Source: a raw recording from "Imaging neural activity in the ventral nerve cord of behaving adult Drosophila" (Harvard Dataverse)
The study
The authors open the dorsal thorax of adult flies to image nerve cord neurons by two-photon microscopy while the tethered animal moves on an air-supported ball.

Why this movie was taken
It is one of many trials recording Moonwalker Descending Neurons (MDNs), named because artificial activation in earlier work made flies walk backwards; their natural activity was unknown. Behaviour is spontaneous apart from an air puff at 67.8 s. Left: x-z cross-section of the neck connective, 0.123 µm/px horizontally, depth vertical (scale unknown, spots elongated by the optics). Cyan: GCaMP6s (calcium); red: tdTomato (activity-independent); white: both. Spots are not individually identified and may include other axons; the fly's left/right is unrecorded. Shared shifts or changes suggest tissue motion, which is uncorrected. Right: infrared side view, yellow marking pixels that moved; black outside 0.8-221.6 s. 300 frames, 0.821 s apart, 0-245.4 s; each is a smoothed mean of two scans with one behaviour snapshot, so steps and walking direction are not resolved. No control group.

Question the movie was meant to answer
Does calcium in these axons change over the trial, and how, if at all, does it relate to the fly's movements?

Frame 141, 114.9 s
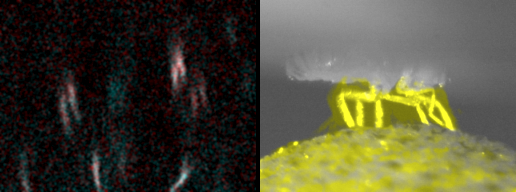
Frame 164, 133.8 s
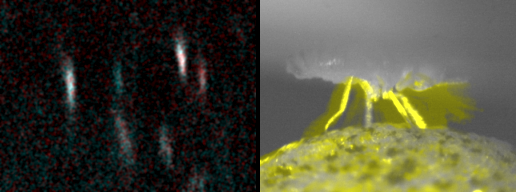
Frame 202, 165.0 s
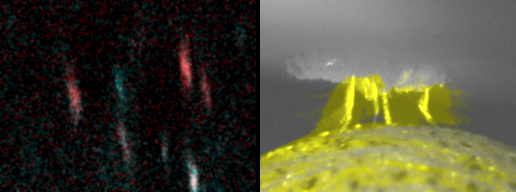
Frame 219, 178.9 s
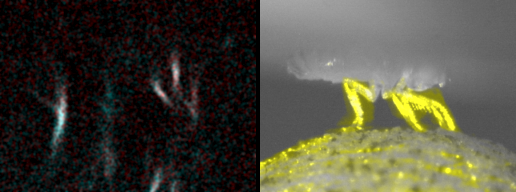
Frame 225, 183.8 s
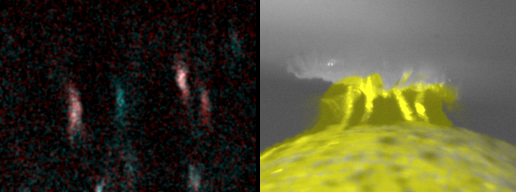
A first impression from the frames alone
Putative MDN axons load with calcium and stay loaded in a motionless fly. Frames: at 105.1 s legs and ball are unmarked and GCaMP6s is climbing in both main profiles. At 210.1 s legs and ball are again nearly unmarked, yet GCaMP6s exceeds tdTomato in both. The profiles are straight, tdTomato persists and the mid-connective profile does not brighten, so tissue motion is a poor explanation. Established: driving MDNs makes flies walk backward, so activity without stepping is not the simple expectation. Other bursts cleared within several seconds, so a plateau lasting into 213 s suggests continued spiking. Inference: the drive may be below stepping threshold, may actively hold or brace the legs, or may suppress forward walking (adult MDNs contact Pair1 neurons, PMC8298091).

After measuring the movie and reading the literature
Backward-walking neurons sometimes active while fly stands still
In one fly, nerve fibres that probably command backward walking were loaded with calcium in 9 of 14 pauses, and in two of these stayed so for most of 22 and 30 seconds with almost no movement, although the other pauses were quiet and a second fly gave no support.

Limits first: this rests on one fly, unidentified axons and no perturbation. The second fly opened gave no support, though it almost never stood still without grooming.

Moonwalker descending neurons make flies back up when driven, and the source paper ties their natural calcium events to brief backward episodes. The first reader saw calcium rising or staying high in a fly that is not stepping.

It is in the pixels. During 104-110 s nothing moves in legs or ball, yet the GCaMP6s/tdTomato ratio climbs from 0.95 to 2.08 on one side and 0.55 to 1.22 on the other, with tdTomato steady. At 208-213 s it declines with tau near 22 s, then 2-4 s once movement resumes. The reader omitted two equally still pauses where the axons are silent (65-67, 160-163 s). Stillness alone does not load them.

Across this fly's three trials 9 of 14 pauses are loaded; mean ratio 2.25 against 1.40 for time-shifted pauses. Without registration it is 8 of 14 and 1.83 against 1.28 (4 of 5,000). Sustained activity is narrower: two long pauses, 22 and 30 s, decline with tau 20-28 s, plus the short 208 s one, whereas comparable loads clear in 4-6 s during movement, with one slower exception.

Could handling of the data produce it? Averaging two scans, smoothing and tissue smear act on both channels; saturation only understates peaks. The mid-profile green is about 11% brighter in pauses, so stillness has a small optical effect, much less than the axon change (43% registration-free), and silent pauses lack the change. Snapshots could hide tiny fast movements, but the yellow tint is computed from full-rate video.

Rises begin 0-6 frames before the stop and, in five of six, continue well after it; sync and smoothing prevent a claim that calcium leads. A final backward push may start some events but does not easily explain the long ones. Continued spiking is inferred; slower clearance at rest is not excluded.

What it does is untested. Headward ball creep favoured loaded pauses (6 of 9 against 0 of 5, p = 0.03, post hoc) but failed a stricter cut (p = 0.086), showed no graded relation, and occurred in fly3 with falling calcium. Pair1-mediated arrest, leg locking by other neurons, or contaminating ascending axons sharing a driver half would fit too.

The nearest paper is the source itself, whose derivative-based detection would miss plateaus; its figures could not be viewed. A preprint finds that driving uncoupled MDNs makes flies pause. New is sustained natural activity in some non-stepping pauses of one fly. Next: all trials of all MDN flies, with ball velocities and scored standing, pushing and grooming.

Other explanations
1. Tail of a brief backward step or push, known MDN behaviour (25%). For: some rises start before the stop, one 5 and one 6 frames earlier; some loaded pauses open with headward ball creep of 3-12 px. Against: rise continues through stillness, and 20+ s declines. Can explain short pauses, not the two long ones easily.

2. Leg push-down/stance, or axons other than MDNs, e.g. moonwalker ascending neurons (20%, overlapping). For: MDN and MAN lines share VT50660-AD; spots unidentified; dMANs respond to push-down. Against: the line is described as labelling MDNs. Not testable here.

3. Weak backward push. For: headward creep in 6 of 9 loaded vs 0 of 5 silent pauses (p = 0.031, post hoc). Against: requiring >0.5 px gives 5 of 9 vs 0 of 5, p = 0.086; no graded correlation (rho 0.23, p = 0.36); fly3 had headward creep in 2 pauses while calcium fell. Not established.

4. Pause type (grooming-related silent, others loaded). For: main 65 and 160 s and 1254 233 s follow or hold foreleg grooming-like postures, fly3's grooming pauses fall. Against: main 5-9 s followed a foreleg movement, 208 s hindleg grooming, both loaded; 1325 141 s silent without clear grooming. Partial.

5. Slower GCaMP clearance at rest. Three low-load pauses that decayed at rest had tau 3-8 s at the middle baseline (baseline-sensitive); not excluded at high load.

6. Tissue motion/optics (about 5% as sole cause). Mid-profile green is also slightly higher in pauses (1.11 vs 1.00 +/- 0.05, 39 of 5,000), so some stillness effect exists, but far smaller than the axon ratio, and silent pauses argue against it.

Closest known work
Nearest: PMC6197219 (opened): same data and neurons; reports event onsets before brief backward walking. New here: sustained calcium in some non-stepping pauses, and silent pauses beside them.

PMC13001486 (opened, passages): optogenetic MDN activation with gap-junction protein Inx8 knocked down makes flies pause instead of back up. Same: MDN drive without backing. Differs: artificial drive, altered MDNs.

PMC8298091 (opened, passages): adult Pair1, an MDN partner, arrests forward walking when activated. Mechanistic lead only.

PMC11446846 (opened, passages): halting neurons; BRK blocks MDN-driven backward walking and arrests legs. Artificial coactivation.

PMC7710706 (opened, passages): MDN targets driving hindleg stance and swing; artificial drive.

PMC9605690 (opened, passages): descending population recordings; very few neurons encode resting, none identified as MDN in what I read.

PMC10076225 (opened, passages): ascending neurons encode resting; MANs encode pushing and backward walking (contamination rival).

PMC6135764 (opened; no matching passage; abstract seen): DNp09 and freezing; different neuron.

PMC6097840 (abstract only): larval MDNs activate backward and inhibit forward crawling.

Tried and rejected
Needed but impossible here: axon identity, leg EMG, ball velocity and full-rate video, perturbation, MAN or reporter-only control (none listed), more flies with true standing.

Came out against or null: graded creep vs calcium (rho 0.23 slope, 0.34 level); creep >0.5 px p = 0.086; slope higher at rest not significant per trial (p = 0.07, 0.12, 0.28); mid profile slightly brighter at rest; fly3 no association; 5 of 14 pauses not loaded; one walking burst decayed slowly (10-13 s). Walking direction before pauses: texture matching failed while the ball moved. Body-registration control unreliable (jumps of 2-4 px), so creep values are approximate. Earlier wording that calcium leads the stop by 1-2 s dropped as unresolved.

